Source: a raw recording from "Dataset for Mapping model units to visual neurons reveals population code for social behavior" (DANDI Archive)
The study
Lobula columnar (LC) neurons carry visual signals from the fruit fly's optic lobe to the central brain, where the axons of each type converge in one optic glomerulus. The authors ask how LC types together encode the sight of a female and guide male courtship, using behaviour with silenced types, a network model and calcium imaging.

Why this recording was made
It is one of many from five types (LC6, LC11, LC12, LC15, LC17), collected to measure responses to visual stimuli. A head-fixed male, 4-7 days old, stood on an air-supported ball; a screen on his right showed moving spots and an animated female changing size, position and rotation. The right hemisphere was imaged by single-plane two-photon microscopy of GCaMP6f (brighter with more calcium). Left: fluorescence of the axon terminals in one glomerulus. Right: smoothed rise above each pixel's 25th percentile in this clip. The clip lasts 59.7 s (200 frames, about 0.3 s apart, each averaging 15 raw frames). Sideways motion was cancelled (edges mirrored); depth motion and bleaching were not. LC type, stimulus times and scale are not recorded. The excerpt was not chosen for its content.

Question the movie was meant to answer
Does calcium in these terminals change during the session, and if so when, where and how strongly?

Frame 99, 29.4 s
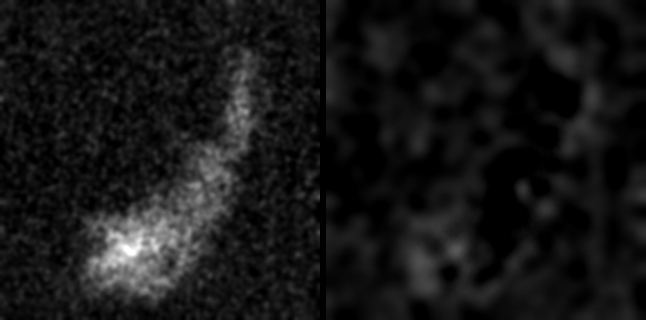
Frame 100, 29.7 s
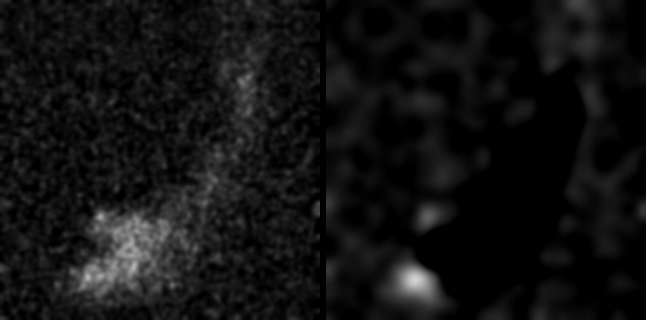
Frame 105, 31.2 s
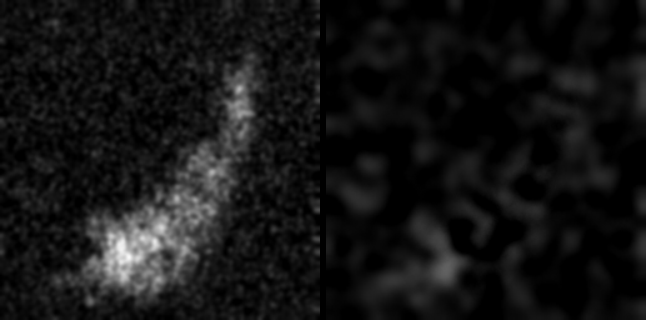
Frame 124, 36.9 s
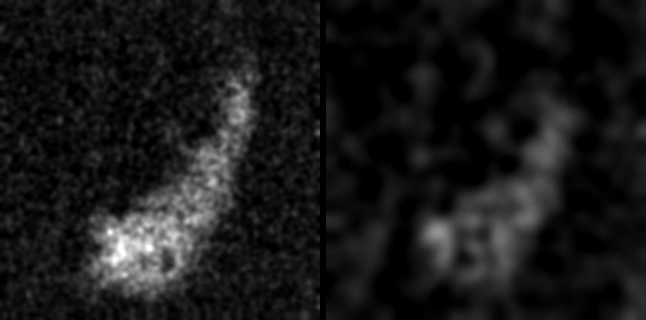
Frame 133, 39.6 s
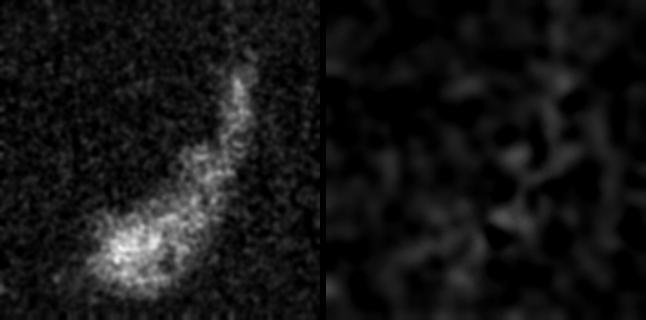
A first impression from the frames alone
A sparse, branched subset of terminals brightens briefly while the brain holds still. Seen: from 36.9 s, and strongest at 37.5 s, a hot patch in the broad end joins a forked trail that runs around the small gap and continues along the middle toward the neck. Most of the arbor gains little. By the earlier measurements the most responsive tenth rose by about 40 percent and the rest by about 10, and the event had faded by 39.3 s. The surround did not change, and the gap and sideways position were stable. Established: GCaMP6f brightens with calcium and fades over several hundred milliseconds. Inference: one or a few LC axons with their boutons were probably active rather than the whole population, as a small object crossing a few receptive fields could produce. Rival: a brief depth shift that brought a bright branch into the plane.

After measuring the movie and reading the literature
A few fly visual axon branches brighten briefly
Once in a minute, for a little over a second, a small, scattered part of a bundle of visual nerve endings in a fly's brain brightened much more than the rest while the brain did not slide sideways, which fits a few nerve cells being active, though what set them off is unknown.

Tests missing or against come first. There is no structural marker, raw time course or stimulus log. The event happened once, did not return at the 10 s repeat of the animated-female stimulus, and an unselected test for a moving pattern within it was not significant (12 of 90 quiet windows as high). I therefore withdraw the claim of several axons firing in order, and leave the trigger open.

An LC glomerulus is a bundle of axon endings from one cell type. Each cell looks at its own patch of the world, but the endings intermingle, so a few active cells should light a scattered, branched minority. The first reader thought this happened at about 37 s.

The brightening is real. In frames 125-128 the hottest tenth rose 32-43% and the rest 6-10%; frames not used for choosing pixels agree. They are the four most extreme of 200 frames. At the 5 SD level, 8.4% of the arbor stands out, against none in quiet blocks. A diffuse rise accompanies it and partly precedes it, so the subset is a hot spot on a small general gain.

Depth motion was the main concern. Three of four depth dips share a pattern (r = 0.89-0.94) that the event does not (r about -0.1). Sideways offset was at most 0.7 px. Averaging 15 raw frames blurs time but cannot make a spatial subset; rigid alignment and edge mirroring cannot brighten interior branches selectively; single-plane imaging can, if a unique depth was visited for a second. Excerpting limits us to one event, and the baseline of the right panel is clip-dependent, so I measured the left panel.

Comparable patchy brightenings occur in 3 of 5 other movies; two cannot be judged. In rec_16055768, a similarly shaped glomerulus, a patch on the concave side of the broad end also lights, by eye. In rec_16055797, patterns in a 30 s block recur at about 10 and 20 s (r = 0.51 and 0.46), matching the Methods' three repeats of a 10 s sequence. So subsets can be stimulus-linked in that fly. The same lag showed nothing in two others. A small stimulus-linked depth change there is not fully excluded.

The source paper sums each glomerulus into one trace. The phenomenon is known: active boutons in the LC6 glomerulus have been imaged separately, some with fields of 20 degrees or less (PMC7744102), and single-cell labelling shows overlapping arbors (PMC5293491). What remains is one more example.

Verdict: a confirmed, probably calcium-based brightening of a subset of terminals in one movie; its cause and number of cells are untested, and the kind is already known.

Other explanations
1. Depth shift bringing a bright branch into plane (about 10%). For: this brain moves in depth often, and the arbor brightens slowly before the event and is at its brightest at 126; one component fitted elsewhere, mainly depth, accounts for about half the event map, which it can also do by absorbing a general gain. Against: map differs from all dip maps; best other matches are 0.54 at its own lead-in (frames 119-122) and 0.51 at 71-74; near-equally bright windows lack the patch. A depth visited once is not excluded.
2. Photon noise (under 1%): ten times quiet SD and reproducible.
3. Residual sideways motion (about 1%): at most 0.7 px, shift model does not help.
4. Broad population response seen unevenly (about 10%). For: diffuse rise; gain alone explains 39-48% of the squared change. Against: similarly bright core and left tissue stayed near 0 (core 0.02-0.16, left -0.06 to 0.16) while the patch rose 0.42-0.65.
5. Spontaneous or movement-related activity instead of vision: a split of the calcium reading, about even with vision. No recurrence at 10 s; background light shows no change at the event above its 0.33-unit frame noise. A moving spot shown once per round would also not recur.

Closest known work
Nearest: PMC7744102 (opened). Fig. 3 supplement 3 (caption read) images GCaMP in putative single LC6 boutons in the glomerulus; active pixel groups respond to small squares, about 30% with focal fields, no more than about 20 degrees across. Same: separate subsets responding within one LC glomerulus. Differs: LC6 only with a known stimulus grid; here type and stimulus are unknown. Left as new: only another example, in males from a courtship study, from recordings published as whole-glomerulus sums.
PMC5293491 (opened): single LC arbors overlap widely in the glomeruli of most types, so few cells should light a scattered set. Anatomy.
PMC9849133 (opened): says object location is theoretically encoded by which neurons of a type are excited; axon topography differs between types.
PMC9651947 (opened): whole-glomerulus responses with shared trial-to-trial gain; no within-glomerulus subsets in passages read.
PMC7442810 (opened): LC11 behaviour; no bouton imaging in passages read.

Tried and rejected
Ordered recruitment of several axons: the hand-picked contrast (0.66, null maximum 0.32) was withdrawn after an unselected test placed 12 of 90 quiet windows at or above the event; that test is noisy, so order is unproven, not disproved. Principal-component removal of depth motion: residual still 8-11 robust SD with three components, but components absorb calcium too, so weak. The p95-minus-median index is dominated by depth dips and the residual-energy counter missed the event. Background light as a stimulus clock: dark at frames 1-4 and about 170-175, but nothing at the event. In rec_16055797, two patterns as two depths: offset at most 0.1 px, but the outline-band correlation with rest falls from 0.99 to 0.92 in both, and a curled process outside the glomerulus brightens with one pattern, so this is not fully settled. Decay time too coarsely sampled to fit.

